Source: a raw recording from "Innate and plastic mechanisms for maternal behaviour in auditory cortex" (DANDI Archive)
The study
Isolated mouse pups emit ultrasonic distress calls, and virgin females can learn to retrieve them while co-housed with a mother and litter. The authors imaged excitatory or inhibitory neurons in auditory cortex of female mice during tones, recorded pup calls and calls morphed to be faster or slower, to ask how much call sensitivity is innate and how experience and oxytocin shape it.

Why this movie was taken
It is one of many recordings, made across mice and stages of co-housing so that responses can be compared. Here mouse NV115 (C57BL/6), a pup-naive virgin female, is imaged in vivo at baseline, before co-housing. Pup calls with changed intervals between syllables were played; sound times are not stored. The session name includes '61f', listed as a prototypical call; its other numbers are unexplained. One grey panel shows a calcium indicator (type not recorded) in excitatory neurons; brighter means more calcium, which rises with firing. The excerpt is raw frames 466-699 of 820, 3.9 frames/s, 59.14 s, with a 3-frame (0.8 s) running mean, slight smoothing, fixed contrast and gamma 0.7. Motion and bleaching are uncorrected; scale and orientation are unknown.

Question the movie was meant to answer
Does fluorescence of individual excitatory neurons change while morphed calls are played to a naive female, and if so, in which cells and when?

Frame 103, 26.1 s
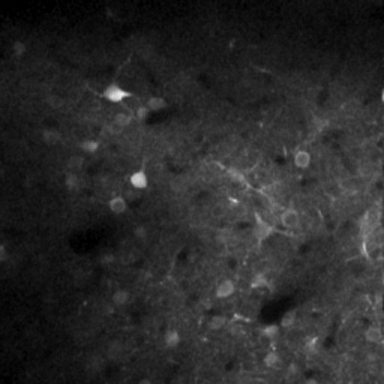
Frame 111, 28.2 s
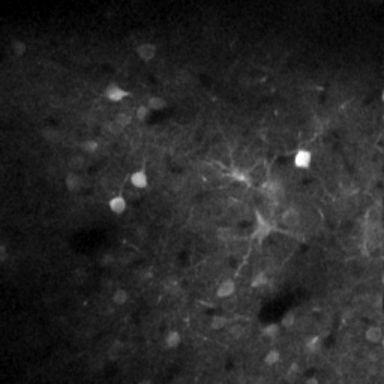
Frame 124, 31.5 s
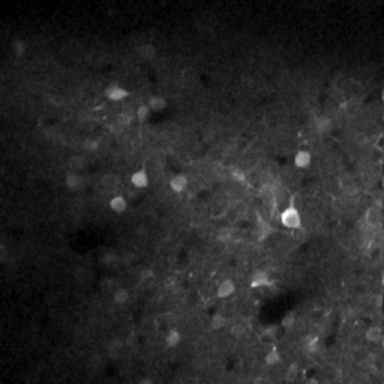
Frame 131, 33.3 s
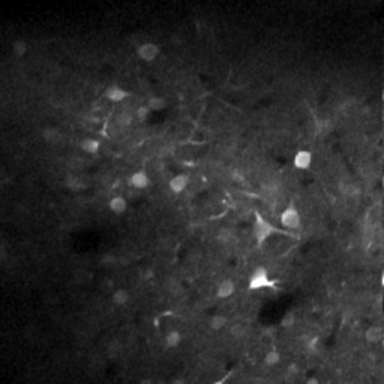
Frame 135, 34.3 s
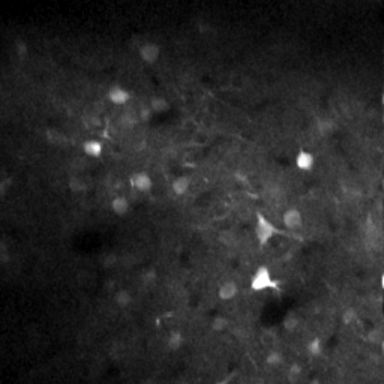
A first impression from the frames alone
One multi-part ensemble appears twice, at about 26-28 s and 57-59 s. Seen: at both times the compact neuron goes from ring to filled, the ring neuron below the upright-process cell brightens, the same beaded process lights, and branching neurites emerge above the triangular cell. The compact neuron also fired near 10 and 34 s with the beaded process dark, so the set is not tied to every burst of that cell. The triangular cell joins the first event but is dimming during the second. Inference: a recurring assembly, driven by the same sound variant or by a repeating spontaneous pattern. The notes mention parts of this, but not that the whole set repeats. Only two occurrences exist, the excerpt ends during the second, and the tissue moves slightly then.

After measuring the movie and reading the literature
Two cells and a fibre flash together twice
In a naive mouse's hearing cortex, two neurons and a thin beaded fibre lit up within about 1.5 seconds of each other on two occasions 31 seconds apart, but the second was only a partial copy of the first, and the whole set did not appear in the one other recording of the same spot.

Tests that would decide the claim cannot be run: sound times are not stored, only 234 of 820 raw frames are available, and neurites cannot be traced in depth. The tests that could be run mostly came out against one repeating whole set.

Seen. A compact neuron, a ring neuron and a beaded process brighten near 26-28 s and again near 57-59 s. These are real signals: controls are flat and the tissue is nearly still at both onsets. The ring cell's second rise is about a third of its first, and the clip ends during it.

Not the same set. In the first event all parts start within about 0.4 s. In the second the ring cell lags the compact cell by 1.2-1.35 s at every threshold tried. The thick branch, strong in the first, is at noise in the second (3,217 against 202). The two moments share 3 of 15 and 13 active regions.

Another recording of the same field, rec_15980700, shows the full set in 0 of 6 measured events. At 36 s the ring, triangular cell and beaded process rise without the compact cell. At 44 s the thick branch rises without the three somata. At 54 s the beaded process and blurred body rise without compact or ring. The compact cell is dimmer in that recording, so a small depth difference weakens its absence but not the other dissociations.

Evidence the other way. Simple circular shifts give p=0.0075 and 0.027 for the main movie, and the largest overlap anywhere exceeds that null (p=0.023). A null that preserves shared bouts gives p=0.062 for this pair and p=0.134 for the largest overlap; 7 of 190 window pairs share as many regions. The ring cell and beaded process rise together in both recordings (r 0.57, 0.68), in 3 of 4 beaded events. A smaller recurring pairing therefore remains possible.

Whether the thin branch, blurred body and beaded process are one out-of-plane cell, or the beaded process belongs to the triangular cell, is unresolved: correlations are mixed.

Running averages blur timing, one optical plane merges neurites, and the excerpt cuts the second event. These could exaggerate simultaneity or hide members, but did not create the brightenings.

Recurring coactive groups are known in mouse cortex (PMC8376248), and auditory cortex recruits differing subsets at each repeat (PMC12685297). The source paper could not be opened. This is real firing in one mouse with a partial coincidence. Cause and sound-locking are untested, and the whole-set assembly is not supported.

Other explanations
1. Sound-locked response to one call variant, about 0.15. For: abrupt onsets in a session that repeats stimuli. Against: ring lag differs by about 1.3 s, and no full repeat in the other tempo-morph recording, though it is not known that the same variant fell in that excerpt. The needed test cannot be run.
2. Recurrent assembly with variable membership (spontaneous or evoked), about 0.2. For: ring-beaded pairing in 3 of 4 beaded events, nominal circular-shift significance. Against: two occurrences, one cut off; bout-preserving p=0.062; compact cell not part of the 36 s event.
3. Focal-plane or motion artefact, about 0.05. Against: still frames in E1 and flat controls. For: one control soma changed during the 42-44 s shift; the compact cell is much dimmer in rec_15980700 (peak 5.3k against 24k), so a small depth difference may weaken its absence there.
Identity of the parts (separate question, unresolved). (i) Beaded process, thin branch and blurred body could be one out-of-plane cell: beaded-blob r 0.50 and 0.42, beaded-thin 0.77 and 0.29; but at 38 s the blob rose 5,182 with beaded only 324 (plane then shifted), and at 44 s blob 1,138 with beaded 219. (ii) The beaded process could belong to the triangular cell: r 0.67 in rec_15980700 but 0.22 in the main movie (p=0.077), and it is dark at 0 and 33 s while that cell is bright. Neither is established.

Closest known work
PMC8376248 (opened, passages read), Long-term stability of cortical ensembles: nearest known. Same: coactive excitatory groups recur in two-photon calcium data, in spontaneous and evoked activity, tested against shuffles. Differs: visual cortex, many repeats. What is left as new here: only that one small set in auditory cortex of one naive mouse partly recurs once, which is not established as an ensemble.

PMC12685297 (opened, passages read), Rapid rebalancing of co-tuned ensemble activity in auditory cortex: states that repeats of one sound activate differing ensembles with high trial-to-trial variability. Same region and method; a partial repeat is compatible with it. Differs: sound times known.

PMC8186908 (abstract only, a check, not opened): stimuli elicit ensembles that recapitulate stereotyped spontaneous patterns.

PMC6737089 (abstract only, a check, not opened): neuronal avalanches in mouse A1; statistics, not identified sets.

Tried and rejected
- Single-arbor explanation, stated firmly in my first draft: tested in a check, mixed result, now only a possibility.
- Sliding E1/E2 templates: recovered both events and a weak one at 3.8-4.1 s in the main movie. A check gives there beaded 408 (noise 227), compact 2,902 (noise 3,286), ring 11; pattern correlation 0.04 and 0.23. Not counted as a third occurrence.
- Event-pair neurite correlations: E1 resembles the 44 s and 36 s events of the other recording (0.52, 0.47) as much as E2 (0.45).
- In a check ring and triangular traces show small bumps near 44 s in rec_15980700; these vanish after local background subtraction.
- Stimulus period from population onsets: none seen by eye, no formal test.
- Fixed-ROI rises at 33 and 38 s in a check include motion and decay from earlier bursts and are read only as rough values.
- rec_15980715: field does not match.
- Processing: the 3-frame mean blurs timing by 0.8 s and can make events look more simultaneous, but cannot create a 1.2 s lag. The single-plane projection merges neurites of different cells. The excerpt hides most of the raw recording and cuts E2.

